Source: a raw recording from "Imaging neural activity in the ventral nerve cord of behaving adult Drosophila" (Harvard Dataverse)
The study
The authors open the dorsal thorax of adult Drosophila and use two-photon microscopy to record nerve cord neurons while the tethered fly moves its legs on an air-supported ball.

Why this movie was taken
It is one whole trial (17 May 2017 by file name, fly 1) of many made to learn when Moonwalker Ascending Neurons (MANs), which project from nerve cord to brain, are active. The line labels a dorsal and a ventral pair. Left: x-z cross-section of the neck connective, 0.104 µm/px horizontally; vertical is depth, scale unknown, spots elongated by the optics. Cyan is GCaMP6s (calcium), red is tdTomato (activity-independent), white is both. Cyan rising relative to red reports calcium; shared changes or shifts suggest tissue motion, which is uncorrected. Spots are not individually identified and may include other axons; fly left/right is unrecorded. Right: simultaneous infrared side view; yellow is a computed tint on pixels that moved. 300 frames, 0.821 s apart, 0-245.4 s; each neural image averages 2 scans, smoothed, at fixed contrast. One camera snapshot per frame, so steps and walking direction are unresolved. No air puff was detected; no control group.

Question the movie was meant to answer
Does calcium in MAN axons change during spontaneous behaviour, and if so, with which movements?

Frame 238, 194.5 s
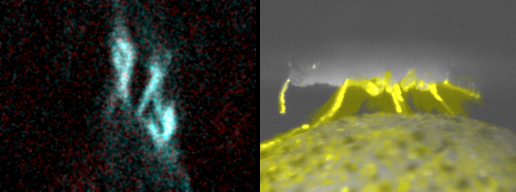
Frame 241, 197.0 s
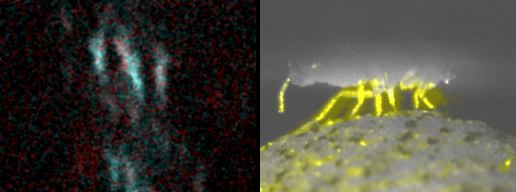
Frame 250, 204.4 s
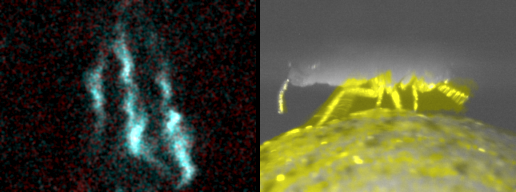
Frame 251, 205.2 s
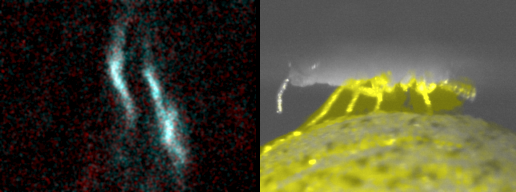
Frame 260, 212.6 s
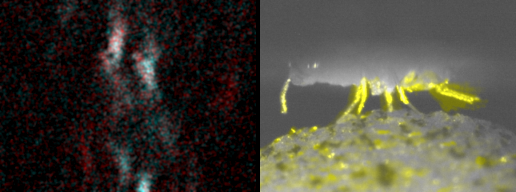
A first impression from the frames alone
MAN axons enter a high-calcium regime late in the trial without a matching increase in movement. GCaMP6s is raised relative to tdTomato in about 60% of samples after 180 s but only about a fifth before (count from the summary), while the fly moves for a similar share of the time. The largest signals (194.5, 197.8, 204.4, 227.3 s) cluster here. Quiet samples, such as both tdTomato-dominated axons at 242.1 s, look like the early ones, which argues against bleaching or a drifting baseline. Inference: the same broad behaviour may be coupled to MAN firing differently depending on arousal, fatigue, struggling or accumulated drive, or a specific action may become common late. One trial cannot separate these.

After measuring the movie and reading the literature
Late calcium surge, carried mainly by one bout
In one of four recordings, calcium in a fly's moonwalker ascending axons was about twice as high in the last minute although the fly moved for about as much of the time; one 25-second stretch carried most of the excess, and its cause, perhaps forceful pushing on the ball, could not be tested here.

What was not tested comes first: pushing could not be scored, so the cause of the late rise is inferred, and the rise is seen in 1 of 4 movies.

Moonwalker ascending neurons carry signals from the nerve cord to the brain. The first reader saw their calcium enter a high regime in the last minute of this trial without more movement. The measurement agrees. With display gamma undone and a mask that follows the tissue, the GCaMP/tdTomato ratio has a median of 0.33-0.38 in each 45-s block before 180 s and 0.74 after. The share of frames above 0.6 goes from 17% to 55%, in both profiles, while the ball moves in about 70% and 74% of frames. The floor is unchanged, absolute green rises, and the last seconds return to baseline, so bleaching and drift do not explain it.

'Regime' is too strong. The rise is made of transients in about three bouts. Without 191-216 s the late median falls to 0.49, and a comparable event occurs at 41 s. If any 66-s window could have been picked, shuffling gives p = 0.06 for the ratio and 0.012 for decay-corrected influx. None of three other trials, one from the same fly, shows a late rise.

Ball and leg motion saturate whenever this fly walks, and they fit calcium poorly. A filament hanging at the left end of the body does better. Rises follow 17 of 23 of its larger wags here and 9 of 10 unpuffed ones in the other trial of this fly, against 5-23% of moving frames without one, and 0 of 5 wags made by air puffs. I infer a passive marker of forceful body jerks. The paper reports that dorsal MAN events accompany pushing with all six legs, and Chen et al. 2023 again find MANs encoding pushing. A chance cluster of such bouts is the likeliest account, at about even odds.

Several results count against it. Wags are not clearly more frequent late (p = 0.15 for any window) nor larger, and 4 of 13 late influx peaks have none nearby. A model fitted before 180 s predicts 0.53 against 0.85. Wags of similar size are followed by larger rises late, which would suit a changing gain. But the unexplained part comes mostly from one bout, the other trial of this fly shows no such change, and summation of close events would look alike.

Shown: a real late calcium rise, not matched by gross movement, in one trial of one fly. Untested: pushing, gain, and any dependence on time in trial. The decisive test is push force and leg pose from the fast video and ball sensors over this fly's consecutive trials.

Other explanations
1. State-dependent gain (arousal, fatigue, struggling): the same action evokes more MAN calcium late. About 20%. For: rises follow 8 of 8 late wags and 9 of 15 early, median rise 0.81 and 0.29, at similar size for wags above 0.05 (0.77 and 0.38); influx per unit of wag 7.7 and 3.3. Against: the movement-adjusted residual (p = 0.002 for this window; 0.044 for any) comes mostly from one bout: without 191-216 s it is 0.005 late against -0.025 early. In the other trial of this fly the slope falls, 3.2 to 2.1. No repeat in 3 movies.
2. Summation: closely spaced events with slow GCaMP6s decay raise the late mean and also the wag-triggered rises. About 20% as the main cause; it surely contributes. Against: decay-corrected influx still rises (0.057 to 0.191), though the 2-s decay was assumed.
3. Imaging artefact, including a different axon entering the plane. About 5%. Against: stable floor, absolute green rise, both profiles together, red late frames. Spots are not identified.
The remaining 5% is left to causes not considered.

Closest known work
PMC6197219 (opened in passages) is nearest: same line and recordings; MAN events accompany six-leg pushing. What is left as new is only the uneven clustering of calcium within one trial, which those passages do not describe.
PMC10076225 (opened in passages): Chen et al. 2023 find MAN encoding of pushing and backward walking, with weaker forward walking, which fits weak coupling to general ball motion. They also describe another class, PE-ANs, whose activity ramps over trains of proboscis extensions with integration over more than 10 s: a precedent for history dependence in ascending neurons, but for other cells and another action.
PMC9411199 (not opened; title and abstract opening only): long-term nerve cord imaging; a lead only.

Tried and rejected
Ball-edge height as a measure of pushing: the edge finder jumped, so its lack of relation to calcium is uninformative, not negative. Red-channel distortion as a measure of body jolts: weak. Ball and leg tint as a predictor: saturates in every bout and explains little in this fly, though in fly2_1818 ball motion alone does well (convolved r = 0.70). The filament as an active organ: puffs move it without calcium, and none is seen in the flies 2 and 5 frames viewed. Filament centroid tracking failed in part in the other movies (missing values). 'More frequent wags late' as a full account: not supported once any window is allowed (p = 0.15). Searches for minutes-long state effects on MANs found nothing closer.

